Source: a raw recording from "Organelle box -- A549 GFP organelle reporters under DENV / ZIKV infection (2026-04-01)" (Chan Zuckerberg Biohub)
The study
Live A549 human lung adenocarcinoma cells, each well carrying one GFP-tagged organelle marker (SEC61B, TOMM20, EEA1 or CLTA), were imaged in 3D every 6 h on a spinning-disk confocal, uninfected or after Dengue or Zika virus was added. Filming began a few hours after virus addition in the infected wells; no dose is given.

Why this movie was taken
It is one of 17 uninfected control fields with the CLTA marker (wells D1, D2), here well D2, for comparison with the infected fields. It was not chosen for what it shows and may be uneventful. Left: GFP-CLTA, a marker for clathrin-coated vesicles, as a maximum projection that may not span the full cell depth; gamma 0.7, fixed contrast, brightest parts can saturate. Right: label-free phase, one plane, reconstructed from brightfield. Four frames, at 0, 6, 12 and 18 h after the first; 0.352 µm per pixel. Cells can move, divide or detach unseen between frames. Bleaching, drift and focus are uncorrected; fields of one well may overlap. Predicted nucleus and membrane channels are not shown.

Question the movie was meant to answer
Without virus, how are the GFP-CLTA signal and the cells' number, shape and arrangement distributed, and do they change over 18 h?

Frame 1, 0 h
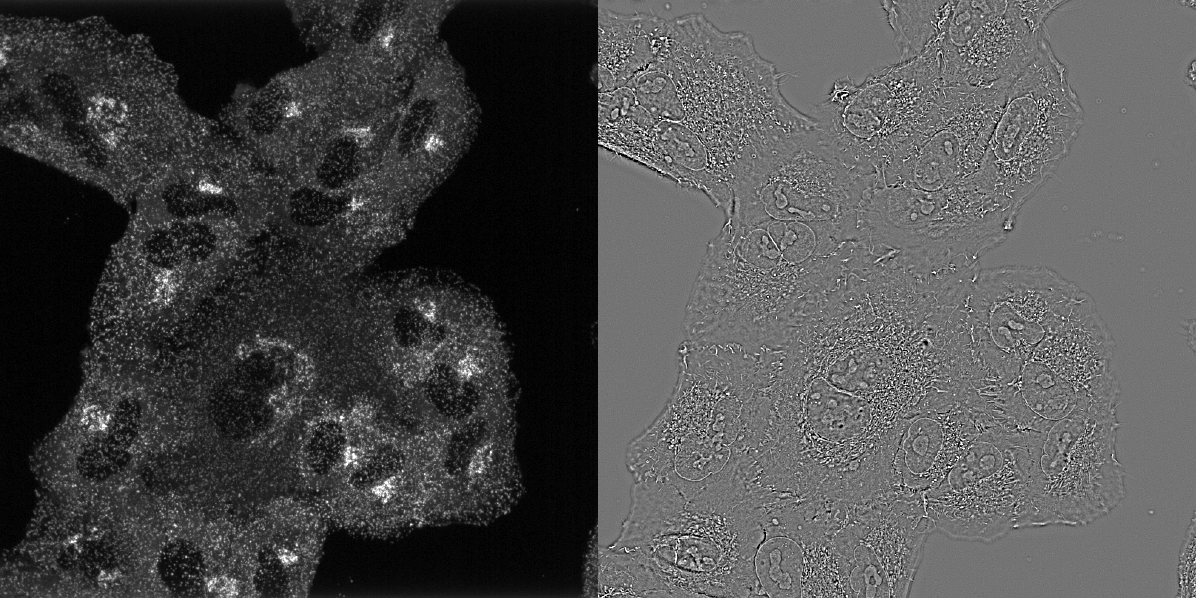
These A549 cells form a healthy, spread epithelial sheet with clathrin in its two usual places. Clathrin light chain A binds the heavy chain in three-legged triskelia, which assemble into coats. From other work, AP-2 recruits them at the plasma membrane to internalise receptors such as transferrin's, while AP-1 and GGA adaptors recruit them at the trans-Golgi network and endosomes to sort cargo toward lysosomes. GFP-CLTA is consistent with both pools: fine puncta across each cell, out to the free margins, probably mostly coated pits and vesicles, and one dense juxtanuclear cluster in most cells, probably trans-Golgi and recycling endosomes. Nuclei exclude the marker, so the puncta over them belong to membrane above or below in the projection.

About 23 nuclei lie in a connected island covering roughly two thirds of the field, bordered by bare substrate where cells extend thin lamellae. Phase shows nucleoli and granular perinuclear cytoplasm, with no obvious rounded mitotic or dying cells. One very large central cell appears binucleate; its clathrin curves around the nuclei instead of forming a compact cluster, and its periphery is dimmer, perhaps because it is flatter. Two ordinary-sized cells, at the upper left and left margin, also hold what look like paired nuclei, but each keeps one cluster beside the pair.

Zika is reported to enter through clathrin-coated pits (PMC6500006); for dengue in A549 cells the route varies, with reports for clathrin in serotype 2 and against it in a serotype 3 strain (PMC4607419). This uninfected field sets the baseline. Pits live about a minute (PMC2731173), so six-hourly frames can follow only the distribution of clathrin and cell behaviour.

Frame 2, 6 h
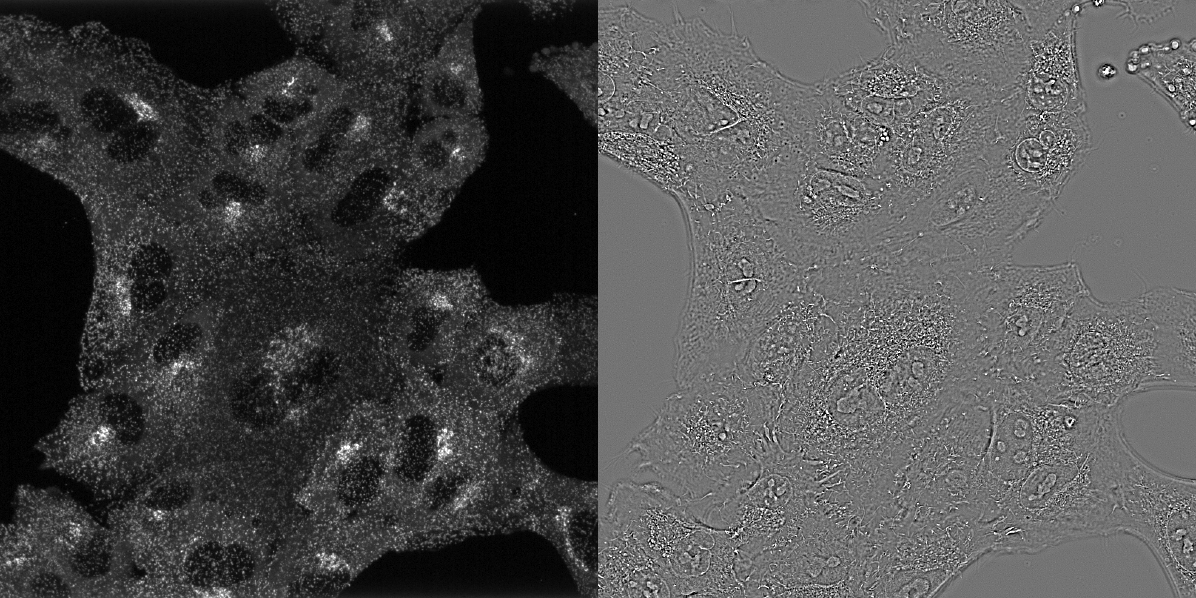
The epithelial sheet is spreading and remodelling by migration while its clathrin system keeps the same layout; cells now cover about three quarters of the field. Cells of the right-hand lobe, which faced bare substrate at 0 h, now join cells at the field's edge and partly enclose a gap of about 750 µm² within view. That gap and the left margin have smooth, concave borders, suggesting actomyosin cables under tension between adhesion points. Inside the island, nuclei have changed their relative positions; six hours is too long to follow every exchange of neighbours.

Clathrin puncta still cover the cells, and most still have a juxtanuclear cluster. In the large binucleate cell, clathrin has shifted from an arc around the nuclei to a looser cap mostly on one side, so its Golgi-endosomal membranes are probably mobile.

Nuclei in view have risen from about 23 to 30. Two compact cells now lie at the upper-right margin where one elongated nucleus was clear before, and along the upper notch two close nuclei, each with its own clathrin cluster, lie where one was. Both pairs may be daughters of unseen divisions, though migration could also explain them, and some of the rise comes from cells entering at the edges. Across the upper-right bay, a cell whose rim only touched the field's edge at 0 h has moved in, with a beaded, bleb-like edge beside a small rounded body, perhaps from stress or death; its fate is unresolved.

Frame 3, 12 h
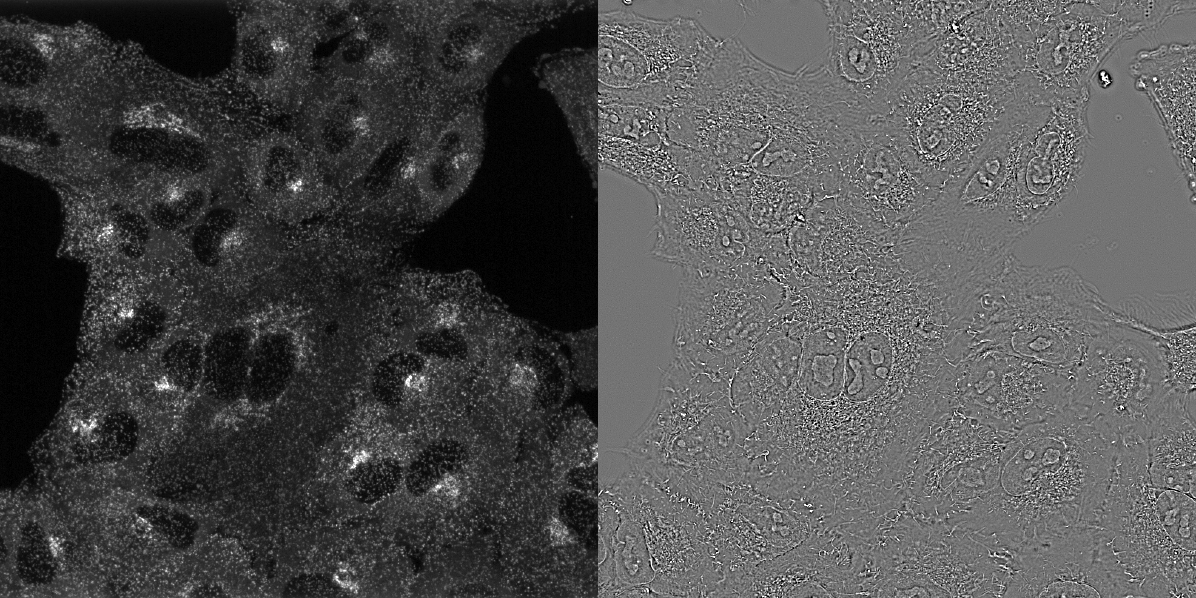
The sheet is sealing its openings: cells have nearly closed the partly enclosed gap on the right, leaving only small slits at the field edge, and have covered the bare notch along the lower margin. Crawling lamellae and actomyosin cable contraction could both do this; six-hour sampling cannot separate them. The left gap and the large upper-right bay remain open, but the left gap has lost about a fifth of its visible area, nearly as much area as the small gap lost. The notch on the upper margin has shrunk by about a third. The number of nuclei in view has hardly changed, about 32 against 30, so spreading and movement of cells, more than added cells, probably account for most of this interval's closure.

Clathrin keeps its two pools as cells rearrange, with puncta throughout and compact juxtanuclear clusters in most cells. In the large binucleate cell, the two nuclei now lie side by side and clathrin surrounds them in loose patches above and below, so the one-sided cap at 6 h was temporary.

The beaded cell across the upper-right bay, if it is the same one, has advanced its flank into the bay by roughly 6 to 10 µm and that edge is smoother, though beads remain at its tip. A cell that is still spreading favours transient blebbing over death. The small body beside it persists, probably debris.

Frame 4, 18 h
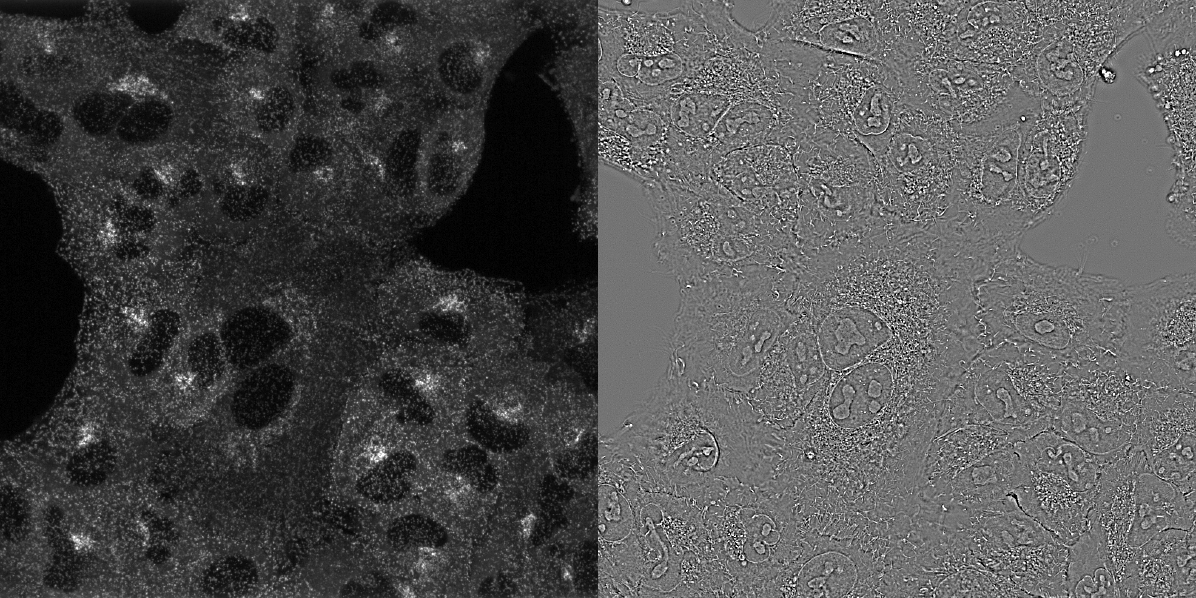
The sheet keeps closing its openings: cells now cover more than 85% of the field, have almost filled the notch on the upper margin and have taken a further eighth or so of the left gap. The upper-right bay has lost about a fifth of its area. Cells also bridge the top of that bay, and its left bank has reached the debris that sat free. About 37 nuclei are now in view, some compact and closely packed at lower right. Division probably contributes, but no mitosis was caught and immigration still counts.

Clathrin keeps its puncta and juxtanuclear clusters despite crowding. Puncta and clusters look slightly softer, but other uninfected fields soften in the same way, so bleaching, focus or thicker crowded cells are likelier than a change particular to these cells. In the giant cell, the paired nuclei have turned by nearly a right angle, from side by side to stacked, probably through microtubule motors or actin flow, with clathrin still in loose patches. Each of its nuclei covers about 330 µm², against roughly 130 to 240 µm² in most neighbours measured. The probable binucleate cell at upper left, recognisable in every frame, has ordinary-sized nuclei and still holds one clathrin crescent capping the junction between them.

The cell across the bay is beaded again. Its upper tip has drawn back a few micrometres, but its lower flank has spread about 9 µm or more into the bay, so it is reshaping rather than retreating; recurrent blebbing in a live, moving cell fits best. Overall, the uninfected baseline is a moving, densifying sheet with stable clathrin organisation.

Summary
Clathrin light chain A joins the coats that internalise surface receptors and those that sort cargo at the trans-Golgi and endosomes. In these A549 cells, GFP-CLTA marks puncta across the cell and a dense juxtanuclear cluster, together consistent with both pools. At 0 h about 23 nuclei lie in a spread island with several free margins. By 6 h cells have joined those at the field's edge, leaving a partly enclosed gap on the right and smooth concave borders that suggest tension, and about 30 nuclei are in view. By 12 h, with hardly more nuclei, they have nearly sealed that gap and covered the lower notch. By 18 h about 37 nuclei are in view and the upper notch is almost filled, while the left gap and right-hand bay remain but are smaller. Clathrin keeps its layout while nuclei shift position. In the giant binucleate cell, the nuclei change their arrangement and clathrin shifts from an arc to a cap to loose patches. One cell across the bay is beaded at 6 h, smoother along its flank at 12 h and beaded again at 18 h, yet keeps spreading into the bay.

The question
Answered for this field, in outline. All four frames show clathrin in fine puncta throughout the cells, with a juxtanuclear cluster in most and no evident GFP-CLTA inside nuclei. This pattern persists over 18 h. Mean signal within cells falls about 14% and puncta contrast about 15%; three other uninfected fields also lose contrast (9 to 15%) with a 2 to 19% fall in signal, so bleaching, focus or crowding could explain it. The arrangement does change: nuclei in view rise from about 23 to 37 by eye, coverage rises from about 65 to 86%, and broad cells at free margins give way to closer packing. The other three fields also fill in (42 to 75% cover at the start, 74 to 96% at the end) and keep puncta and clusters. Cell shapes stay mostly flat and polygonal. One field cannot separate division from immigration, and six-hour sampling misses coat dynamics. Thirteen control fields were not examined.

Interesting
1. Cells bordering the left gap tend to hold their clathrin cluster on the gap side of the nucleus. In 11 sightings of nuclei within 30 µm of the gap, the cluster lay within about 66° of the direction to it, most tightly at 12 h. This could be Golgi and endosome reorientation toward a free edge, as in other migrating cells. Low to moderate confidence; the sightings repeat a few cells, and positions were picked by eye. Test: measure nucleus-to-cluster angles across all control fields, with Golgi and centrosome labels.

2. The giant cell has two enlarged nuclei (about 330 µm² each at 18 h) and dispersed clathrin, whereas the upper-left probable binucleate cell has ordinary-sized nuclei and keeps one cluster throughout. Two nuclei alone therefore do not seem enough to disperse the cluster. Failed cytokinesis or fusion, then further genome doubling, could leave multiple microtubule centres. The difference is clear; the cause is a guess. Test: measure DNA content, label centrosomes and Golgi, and film from division.

3. Between 6 and 12 h the small enclosed gap lost over 90% of its visible area and the left gap about a fifth, yet the areas covered were nearly equal (about 650 to 700 µm² each). Per length of visible rim the small gap closed roughly two to three times faster. In other epithelia local edge curvature sets edge speed (PMC4510701); gap size or cell supply could also matter. Moderate confidence in the contrast, low in the cause; part of both gaps is out of view. Test: make patterned gaps of set sizes, image actomyosin, and inhibit myosin II or Rac.

